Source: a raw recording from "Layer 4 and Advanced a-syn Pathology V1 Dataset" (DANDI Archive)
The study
Alpha-synuclein preformed fibrils (PFFs), which seed Lewy-like aggregates, were injected into mouse primary visual cortex (V1). Neuronal calcium was then imaged in vivo, in layer 4 (Scnn1a-Cre:GCaMP8s mice, 3-6 months after injection) and at an advanced stage (Thy1-jRGECO1a mice, 11-13 months).

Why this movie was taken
It is one of many runs collected to follow V1 activity, here a spontaneous run in live Scnn1a-Cre:GCaMP8s mouse 1305, 6 months after injection. The file does not say whether this mouse received fibrils or was a control. Two-photon imaging; GCaMP8s is mainly in layer 4 excitatory neurons, brightens when they fire and does not label aggregates. Left: fluorescence, fixed contrast. Right: same field, dF/F above each pixel's 30th percentile in this clip, 0% (black) to +121% (white); fine speckle is noise and embossed edges are tissue motion. Imaged at 10 Hz; 4 raw frames averaged per movie frame (0.4 s), 150 frames, 0-59.6 s, an excerpt (raw frames 374-973 of 3000). Rigidly aligned, smoothed, downsized; bleaching uncorrected. Spatial scale not recorded; orientation may be rotated or mirrored. No stimulus times are given.

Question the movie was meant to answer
What spontaneous activity, if any, do labelled V1 neurons show during this minute, and how is it distributed across cells and time?

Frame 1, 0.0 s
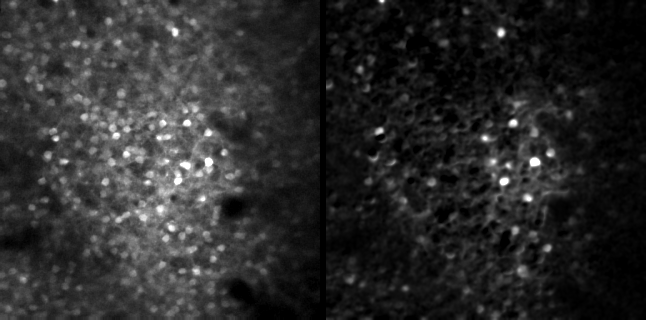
The labelled cells are mostly layer 4 excitatory neurons of V1, the main cortical recipients of visual thalamic input, and they also excite one another and are held in check by local inhibitory cells that carry no label here. When one fires, calcium enters through voltage-gated channels, binds GCaMP8s and brightens the soma; the signal outlasts the spikes, so each 0.4 s frame reports recent firing rather than single spikes. In other work, PFFs recruit endogenous alpha-synuclein into aggregates that can disturb synapses and excitability, but aggregates are invisible here and this mouse's treatment is unknown. With no stimulus times given, the run asks what the circuit does spontaneously.

At the start, activity is sparse. Hundreds of somata sit in glowing neuropil, interrupted by dark, unlabelled gaps that are probably blood vessels, yet only about a dozen stand clearly above their own baseline in dF/F. Several of the strongest lie loosely grouped on one side of the densely labelled patch, near the vessel-like gaps, with a few isolated active cells elsewhere. Many cells that look bright in raw fluorescence are near baseline, so their brightness probably reflects expression or resting calcium. Crescent-shaped edges beside some somata suggest slight tissue displacement, so only filled, soma-shaped signals count as firing.

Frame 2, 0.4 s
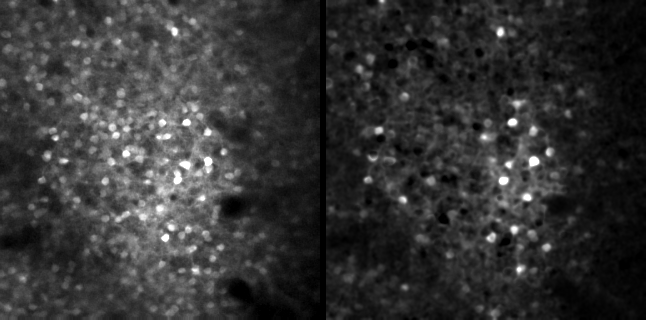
Layer 4 recruits a few more neurons while most of those already active stay bright, so the active group widens rather than being replaced. Filled somata brighten at the edge of the dense patch away from the vessel-like gaps and below the strongest group, including one that also jumps in raw fluorescence, which makes firing likelier than a motion edge. The strongest cells barely change; they may still be spiking, or GCaMP8s calcium may not yet have cleared. Two weaker spots near them fade, so the cells are not moving in lockstep.

The neuropil between somata also rises modestly across the patch. It mixes labelled dendrites and axons, so this probably reflects a shared rise in local synaptic drive, with many somata staying below threshold and standing out as dark discs. However, the embossed texture has also eased, so part of the diffuse rise and some of the dark discs could come from tissue settling back toward its usual plane.

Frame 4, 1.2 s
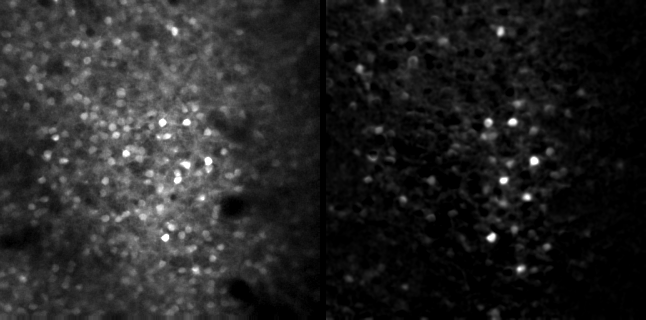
The shared rise in layer 4 is collapsing, while a small set of neurons stays active. Over 0.8 s the neuropil falls back close to baseline in the lower patch and to about half its peak in the upper field, and most of the moderately active somata fade with it. This probably reflects waning shared synaptic input, as excitation subsides or local inhibition catches up. The dark discs lose contrast as the neuropil falls, suggesting that many were quiet cells seen against brighter processes. However, embossed texture returns during the fall, so tissue movement may still account for part of it.

About half a dozen strong cells stay bright. They are probably still spiking, though clipping at the top of the dF/F scale could hide some decay. Two neurons outlast or oppose the falling drive. One in the lower part of the patch, already recruited by the shared rise at 0.4 s, climbs on to the ceiling by 0.8 s and stays there. Another, beside an already active cell at the group's upper edge, climbs more gradually and peaks at 1.2 s as the neuropil falls. Firing in the second cell is therefore not simply following the population-wide signal, whereas the first may have been started by it.

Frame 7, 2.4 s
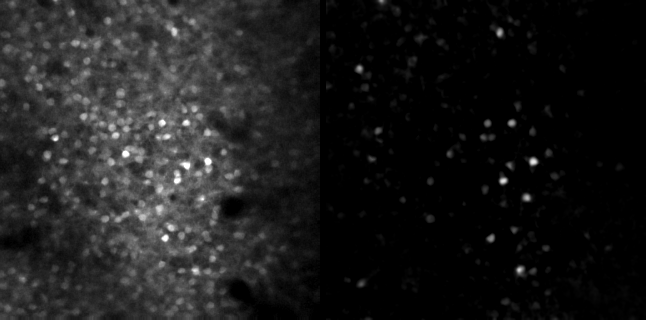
The shared episode in layer 4 has ended, leaving a thin set of neurons whose own activity is winding down. The neuropil drops mostly within the first 0.4 s and is near baseline across the patch by 2.4 s. It stays low after the embossed texture eases, which makes a genuine loss of shared synaptic drive likelier than the earlier movement alternative.

The late-rising neuron in the lower patch dims steadily, losing about half its signal by 2.4 s, as expected if its burst stopped and calcium was cleared. The pair at the group's upper edge fades at much the same pace; the late-rising member, which peaked at 1.2 s, falls slightly faster than its companion. The three therefore probably stopped or tapered together as the drive ended. Two neurons nearer the vessel-like gaps remain brightest, with only slight dimming, suggesting continued spiking. Two others below them dip at 1.6 s and partly recover; because the texture is still embossed then, this may be movement rather than renewed firing. No strong new cell joins.

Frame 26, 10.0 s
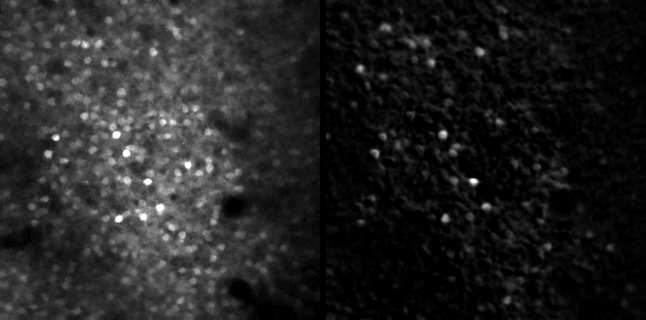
Layer 4 activity passes from one sparse set of neurons to another. The strong cells near the vessel-like gaps fade over about 4 s and are near baseline by 6.4 s. GCaMP8s normally clears faster than this after brief firing, so their spiking probably tapered rather than stopped at once.

The replacements start at different times. One neuron in the middle of the patch emerges by 7.6 s and strengthens through 10.0 s, while one in the upper field builds from about 6.4 s. Another mid-patch neuron, barely visible at 8.8 s, then brightens sharply in both raw fluorescence and dF/F, consistent with a fresh burst. Several cells below it and on the side away from the gaps also brighten by 10.0 s. This staggering suggests local or cell-specific drive rather than a repeat of the shared episode.

One isolated upper cell, near the edge away from the gaps, stays active throughout, probably through repeated firing. Shared drive is weak but not absent: the quiet tissue brightens by several percent over the whole patch at 3.6 s and again, more weakly, at 4.8 s. Embossed texture accompanies both, but sideways movement alone would not raise the total signal of the field, so the 3.6 s rise at least is probably a small real pulse.

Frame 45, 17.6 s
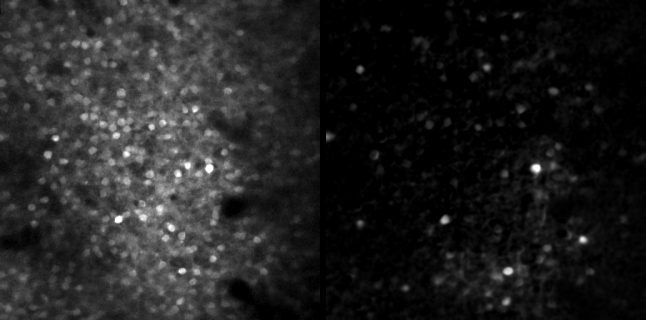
Layer 4 winds down almost to silence, then starts a new, more localised bout. The mid-patch neuron that burst at 10.0 s dims by 11.2 s but stays faintly active at 13.6 s, again suggesting tapering spikes. By 15.2 s the neuropil is dark and only scattered somata remain, several newly visible in the upper field; by 16.4 s most are faint. Embossed texture is nearly absent then, so this is probably a real lull in shared synaptic drive.

By 17.6 s one neuron near the vessel-like gaps and another beyond them brighten sharply, consistent with bursts begun within about 1.2 s. A lower-patch cell already faintly active strengthens, and another on the side away from the gaps recovers after dimming. Neuropil also rises, mainly around the gap-side burster and in the lower patch. Unlike the first patch-wide rise, this suggests regional input or local recurrent excitation, though labelled processes of the bursting cells may contribute. The isolated upper cell remains active throughout.

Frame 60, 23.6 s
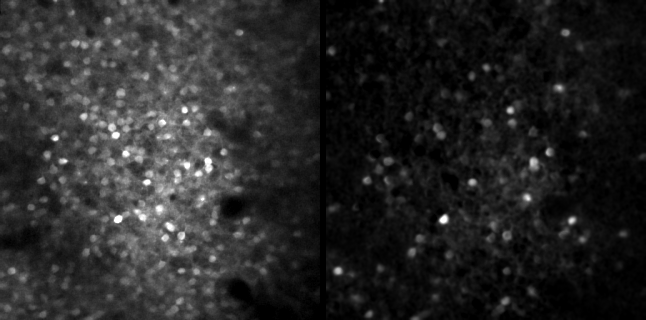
Layer 4's localised bout is brief, and a broader, more sustained rise replaces it. By 18.4 s the regional neuropil signal has collapsed and the lower-patch neuron dims, while the gap-side burster fades more gradually through 19.6 s, consistent with an ended burst and calcium clearance.

After a short field-wide dip at 19.2 s, neuropil rises across most of the patch by 20.0 s and remains elevated through 23.6 s, again leaving many somata as dark discs. Its persistence favours renewed shared synaptic drive over a brief displacement, though movement may add texture. Under this drive neurons take turns: one beside the upper gap is bright by 20.8 s, the gap-side burster rebrightens at 21.6 s, and a mid-patch cell peaks around 22.4 s before dimming. By 23.6 s the burster's immediate neighbour and another cell near the lower gap have brightened. Shared input probably raises excitability, while cell-specific input and local inhibition set the timing. One neuron away from the gaps stays near the display ceiling from 18.4 s, suggesting repeated firing. The isolated upper cell that had been active since the start fades to near baseline by about 23.2 s, so its long run of firing ends even though shared drive is up.

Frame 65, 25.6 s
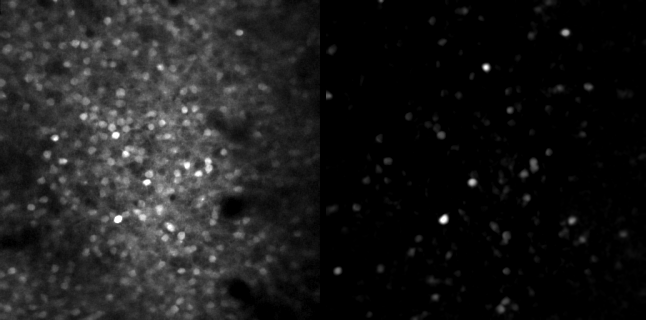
The sustained rise in layer 4 breaks up, leaving a few neurons firing on their own schedules. Neuropil drops sharply by 24.0 s, recovers weakly at 24.8–25.2 s, mostly in the gap-side half, and is nearly dark by 25.6 s. Shared synaptic drive is probably waning in pulses: quiet somata lose proportionally less signal than the neuropil around them, so the last step is not a uniform dimming of the image, although a small focal shift could add to it.

The gap-side burster, its neighbour and the cell near the lower gap fade progressively, consistent with spiking that has stopped or tapered while calcium clears. A soma just below the burster brightens modestly by 24.8 s. A mid-patch neuron dips, then climbs to a peak around 24.8–25.2 s. An upper-field neuron jumps by 25.2 s and stays bright as the neuropil vanishes, so its burst probably reflects cell-specific input more than the regional signal. A neuron in the far upper field on the gap side brightens to a peak at 24.8 s and is fading by 25.6 s, a burst of about a second; the earlier isolated upper cell remains silent. The neuron at the display ceiling persists, suggesting continued firing.

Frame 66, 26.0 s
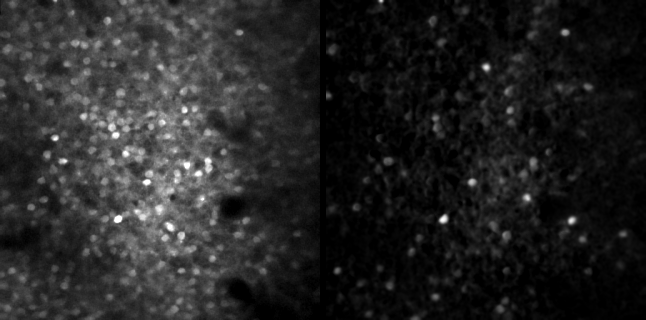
Layer 4 receives a new pulse of shared drive within 0.4 s of the near-silent neuropil, and two gap-side neurons respond far more strongly than their neighbours. Neuropil rises by roughly a tenth across the whole field, most clearly around the soma group near the gaps. This probably continues the waning, pulsed input described before. Fine texture returns with it, but the tissue hardly shifts between these two frames, so movement explains little of the rise.

The soma between the burster group and the lower gap, last active at 23.6 s, and another just across that gap, bright from 20.8 s and since fading, both brighten sharply as compact, filled discs. That makes resumed spiking likelier than displacement. The burster and its neighbour do not rebrighten, so the pulse does not simply reactivate the previous group. In a small mid-patch cluster, one soma dims as two adjacent ones brighten, too small a swap to separate from a focal shift. The neurons already strongly active persist, with the upper-field burster slightly dimmer.

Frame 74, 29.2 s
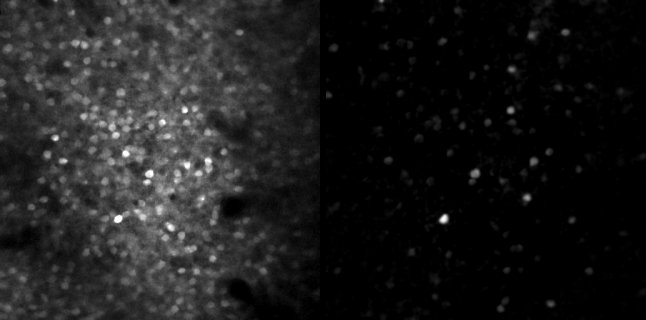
Layer 4's shared drive moves across the patch and then collapses, while individual neurons hand activity on. By 26.4 s neuropil signal is concentrated in the lower, gap-side part. It spreads weakly over the patch at 26.8 s, is confined mainly to the upper field by 27.2 s, rises across most of the patch at 27.6 s and is nearly dark by 29.2 s. The 27.6 s rise is smooth, with dark discs, which favours a real synaptic pulse; the embossed 27.2 s phase is less certain.

The upper-field burster fades as a neuron on its gap side bursts at 27.6 s and decays. A mid-patch neuron dims while its touching neighbour climbs from 27.2 s and stays bright, also in raw fluorescence, so this is probably a change in which cell is firing rather than a focal shift. A neuron beside the upper gap rebrightens at 28.8 s, after the pulse has waned. The two gap-side responders decay, the one across the lower gap faster. The far upper cell on the gap side, which had burst near 24.8 s, recovers briefly with the 27.2–27.6 s rise and then fades, so its firing seems to follow the drive in its own part of the field. The neuron at the display ceiling persists.

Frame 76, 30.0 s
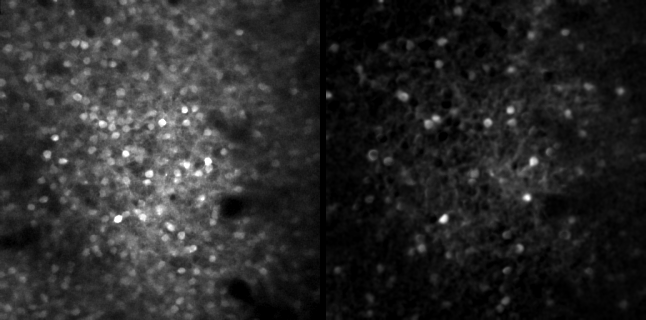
Layer 4's shared drive returns within 0.8 s of the lull, building first on the gap-side and then spreading across the patch. Neuropil signal appears faintly by 29.6 s, most clearly between two gap-side somata, and by 30.0 s is broad, with dark discs of quiet cells and fine strands that are probably labelled dendrites or axons. The lower vessel-like gap stays dark, which argues against a uniform brightness change, though movement may still add texture.

Neurons join at different speeds. The soma near the lower gap, fading before, rebrightens by 29.6 s and strengthens further; it was one of the two responders at 26.0 s. The soma above it follows mainly by 30.0 s; it was active near 23.6 s but did not answer the 26.0 s pulse. The other 26.0 s responder, across the lower gap, stays faint this time. Successive pulses therefore recruit overlapping but different neurons, even within this small group. An adjacent pair in the upper mid-patch brightens by 30.0 s, as does another soma beyond it, consistent with fresh firing. The mid-patch neuron that took over at 27.2 s dims despite the rising drive, so its spiking has probably tapered. The neuron at the display ceiling persists.

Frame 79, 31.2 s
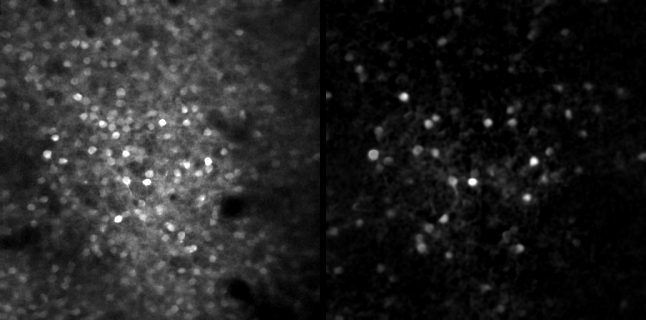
Layer 4's shared drive contracts toward the gap side and weakens, while firing in individual neurons outlasts it. Neuropil is strongest around the two gap-side somata at 30.4 s, then falls; by 31.2 s only a weak mesh remains, still clearest between the mid-patch and the gaps. Most of the upper mid-patch neurons that had joined peak at 30.4–30.8 s and then dim, consistent with tapering spikes as input wanes. The lower-gap cell fades steadily, but the soma above it holds at the display ceiling through 31.2 s, so it probably goes on spiking.

A mid-patch neuron bursts by 30.4 s, reaches the display ceiling by 30.8 s and stays there. As the neuropil weakens, its neighbour brightens at 31.2 s together with a thin process, also visible in raw fluorescence. This is probably a dendrite carrying calcium from back-propagating spikes or local synaptic input, though a small focal shift could help reveal it. A cell far from the gaps fills from a ring to a bright disc, so new firing again continues without strong patch-wide drive.

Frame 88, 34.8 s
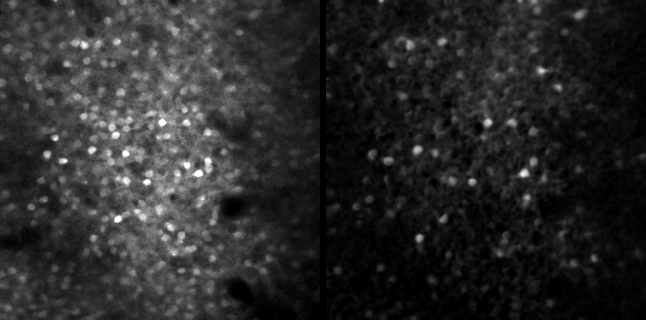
Layer 4 gets two further pulses of shared drive, while its bursting neurons rise and fall on separate schedules. Neuropil rises broadly at 32.0–32.4 s, drops by 32.8 s, then returns by 33.6 s and concentrates in the upper, gap-side field by 34.8 s. Strong embossing at 32.8–33.6 s leaves that transition uncertain, but the later signal is smoother and regional, favouring local synaptic drive.

The mid-patch neuron that reached the display ceiling fades progressively as its neighbour peaks around 32.0–32.4 s and then dims. The neighbour's process stays visible through that peak and fades with the soma, which strengthens the dendritic-calcium reading over a focal shift. A neuron on the side away from the gaps and one in the lower patch burst by 32.4 s; both keep a residual signal.

By 34.4 s a compact gap-side soma brightens in raw fluorescence and dF/F, alongside an upper-field cell. A mid-patch neuron that had faded also rebrightens from 33.6 s, probably resuming firing as regional drive builds.

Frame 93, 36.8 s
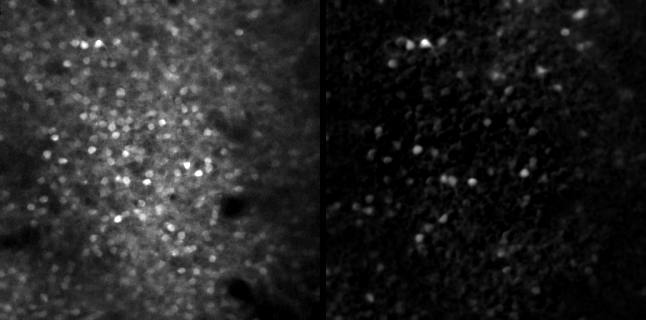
Layer 4's regional drive wanes without shutting off, and a few neurons fire on through the decline. The upper, gap-side neuropil signal falls by more than half by 35.6 s, then lingers weakly through 36.4 s, with a denser diffuse patch around one upper-field soma, before dropping again at 36.8 s. Embossed texture strengthens during the fall, so movement may exaggerate it. A mid-patch neuron and its gap-side companion dim with the neuropil, suggesting their firing depended on that input.

Against this decline, an upper-field neuron bursts. Its thin process is visible at 35.2 s while the soma is still faint; the soma then brightens sharply by 35.6 s and reaches the display ceiling by 36.4 s, where it stays at 36.8 s, also in raw fluorescence. The process is probably a dendrite, and its early signal could reflect synaptic input before strong spiking, but a focal shift could also reveal it first. In the mid-patch, one neuron jumps at 35.2 s and dims by 36.4 s, while a nearby one peaks at 36.0 s. The compact gap-side soma dims after 36.0 s, consistent with tapering spikes.

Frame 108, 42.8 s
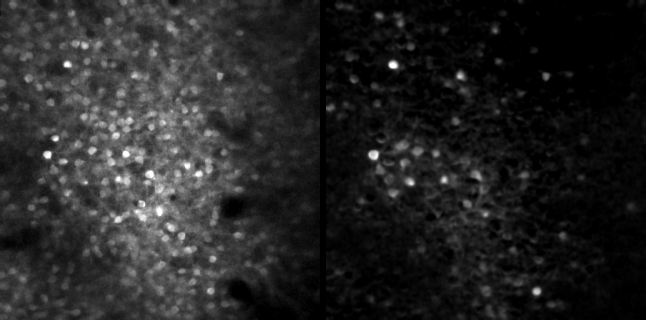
Layer 4 falls into a deep lull, then rebuilds activity in the middle and lower patch. The upper-field burster hands its peak to the neighbour beside it at 37.6 s; both then dim, the neighbour lingering as its spiking probably tapers. At 38.0 s many mid-patch and gap-side neurons fade together, and by 38.8 s the neuropil is almost black and somata are faint, suggesting little shared synaptic drive. The tissue jitters through this lull, so its exact depth is uncertain. A brief rise at 40.0 s is embossed and gone by 40.8 s, but it lifts the total signal over the whole field, which sideways movement alone would not do, so it is probably a weak real pulse.

Neurons restart before strong drive returns. One below the fading pair strengthens to the display ceiling, while two mid-patch cells brighten by 40.8 s and 41.6 s. Neuropil then builds near the lowest gap, and by 42.8 s rises around the mid-patch group and below it, sparing the upper gap-side field, as a neuron at the edge away from the gaps and another near the lowest gap burst. This regional pattern suggests local input or recurrent excitation. Rings and crescents beside some somata remain hard to separate from small tissue displacement, so the compact, filled cells are the secure ones.

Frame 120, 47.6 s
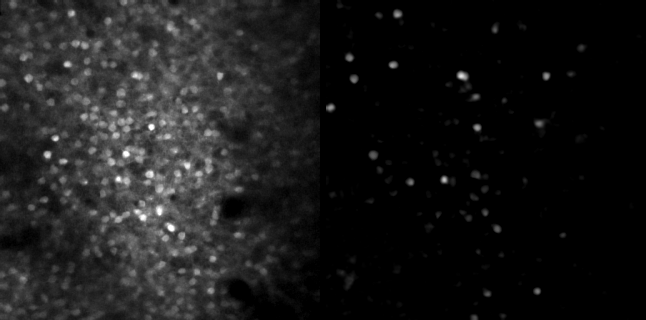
Layer 4 activity migrates from the lower patch to the upper field, then its shared drive shuts off almost completely. Neuropil signal retreats toward the lowest gap by 43.6 s, where two nearby somata brighten in turn. An elongated soma, or touching pair, bursts just below them by 44.4 s, also in raw fluorescence, and fades slowly. A gap-side neuron flares at 44.0–44.4 s and is dim by 45.2 s, so its burst was probably brief.

The lower drive spreads over the whole patch by 44.8 s, and at that moment an upper-field neuron jumps to near the display ceiling and stays bright, with diffuse signal beside it that probably includes its own processes. Neuropil falls back by 45.6 s, then rises broadly again at 46.4–46.8 s, now strongest in the upper field, as a neuron farther out on the gap side bursts. By 47.6 s neuropil is nearly black while compact somata persist. Many somata dim together; quiet ones lose proportionally less than the neuropil around them, so lost neuropil contamination probably exaggerates their decline more than any change in focus does.

The neuron at the edge away from the gaps fades gradually, suggesting tapering spikes.

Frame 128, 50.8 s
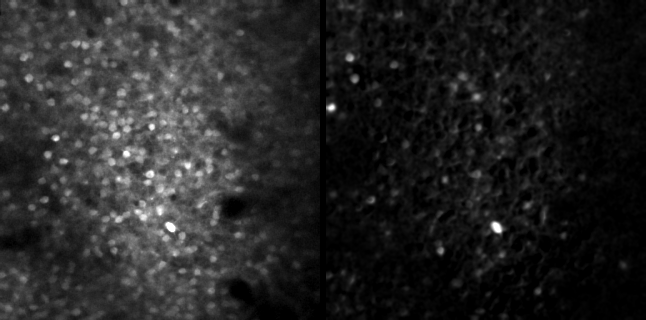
Layer 4 stays in a sparse lull until one lower-patch neuron fires an intense burst, lighting up its surroundings. A brief neuropil pulse at 48.8 s is gone by 49.2 s; a mid-patch neuron and a lower-patch one brighten with it and then fade over the next 2 s, consistent with short bursts.

Between 49.6 and 50.4 s the elongated soma that burst at 44.4 s jumps from dim to the display ceiling, also in raw fluorescence. Fine strands radiate from it within a diffuse halo. The strands are probably its dendrites, filled with calcium by back-propagating spikes; the halo may combine its own processes, some out of focus, with synaptic activity in neighbours, few of which brighten strongly. The halo largely disappears by 50.8 s while the soma stays saturated, as expected if thin processes clear calcium faster.

As the halo goes, a separate pulse of shared drive lifts neuropil over most of the field by about a tenth at 50.8 s, largest in the upper field and far from the burster. Its texture is embossed, but movement alone would not raise the whole field. A neuron at the far edge, away from the gaps, which has been active since about 43 s, climbs back to the display ceiling, while the upper-field neurons fade.

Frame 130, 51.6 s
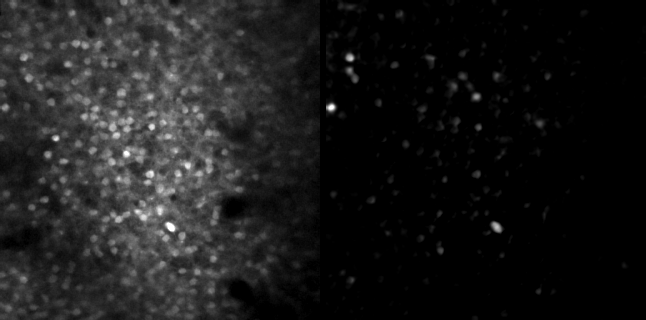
Layer 4 settles back into a lull, and its intense lower-patch burst is now ending. The elongated soma drops below the dF/F ceiling by 51.2 s and dims further by 51.6 s. Spiking has probably stopped or slowed while calcium clears, with the earlier clipping having hidden the start of the decline. Its halo and strands are gone while the soma stays well above baseline, consistent with thin processes clearing calcium faster.

Neuropil falls to near black by 51.2 s and stays there after the embossed texture disappears. Shared synaptic drive is therefore probably low, and the pulse at 50.8 s lasted only about one frame.

Firing is now scattered. The far-edge neuron remains near the ceiling, suggesting continued spiking. An isolated upper cell, weak at 50.4 s, has roughly doubled its signal by 51.2 s and stays bright, so it has probably begun a new bout, while a cell just below it dims. A soma near the upper gap stays modestly above baseline, possibly weak, cell-specific firing, but the burst recruits no strong new group.

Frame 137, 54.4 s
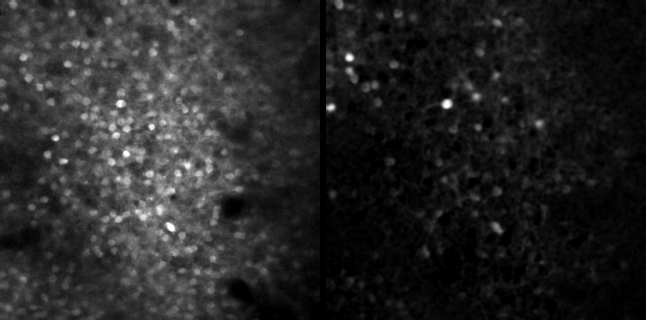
Layer 4 comes out of its lull as shared drive rebuilds, and one upper-field neuron fires a strong burst within it. A flicker at 52.0 s, gone by 52.4 s, is embossed, but it lifts neuropil across the patch by several percent, so it is probably a weak, very brief pulse with movement on top. From 53.2 s a smoother neuropil rise with dark discs, strongest in the upper field, favours renewed synaptic drive; it extends through the mid-patch by 54.4 s.

The burster is modestly bright at 53.6 s with a thin process already visible, then jumps to the display ceiling by 54.0 s, also in raw fluorescence. The process dims by 54.4 s while the soma stays saturated. It is probably a dendrite, carrying synaptic or early back-propagating-spike calcium and clearing it faster than the soma.

The soma near the upper gap doubles its signal with the neuropil, so it is probably now firing under the shared drive. The isolated upper cell climbs to the display ceiling by 53.2 s and stays there, suggesting stronger or repeated firing. The far-edge neuron only eases below the ceiling, but the elongated lower-patch soma keeps fading, so shared drive, weakest in the lower patch, does not revive all recent bursters.

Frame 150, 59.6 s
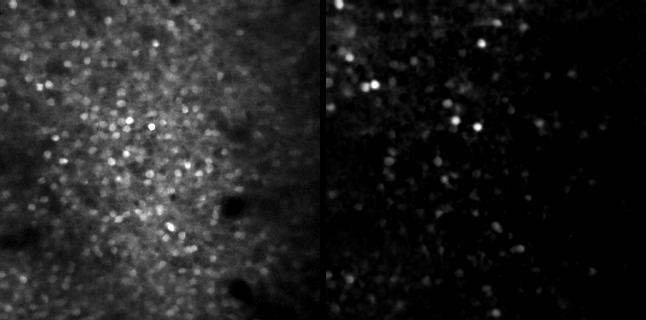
Layer 4 gets its last shared pulses, then falls quiet on the gap side while scattered neurons keep firing. After an embossed phase at 55.2 s, the neuropil rises with dark discs at 56.0 s and smooths by 56.8 s, favouring real synaptic drive. It fades by 57.6–58.0 s, returns field-wide at 58.4 s with some embossing, and by 59.6 s is nearly black on the gap side, with a weak signal left in the upper field away from the gaps.

The upper-field burster stays at or near the ceiling until 58.4 s, suggesting repeated spiking, then dims sharply by 58.8 s. A cell on its gap side jumps at 55.6–56.0 s and its closest neighbour at 56.8 s; both dim and rebrighten at 58.4–58.8 s, with the last pulse, probably firing again. Low in the patch, adjacent somata beyond the elongated one burst by 56.8 s, then fade. Two touching cells away from the gaps are both bright at 57.2 s; one then leads and the other overtakes it by 59.6 s, as a new upper cell fires from 58.4 s.

The minute thus ends as it ran: brief shared pulses over sparse, staggered, cell-specific bursts. Without treatment or controls, none of this can be attributed to alpha-synuclein.

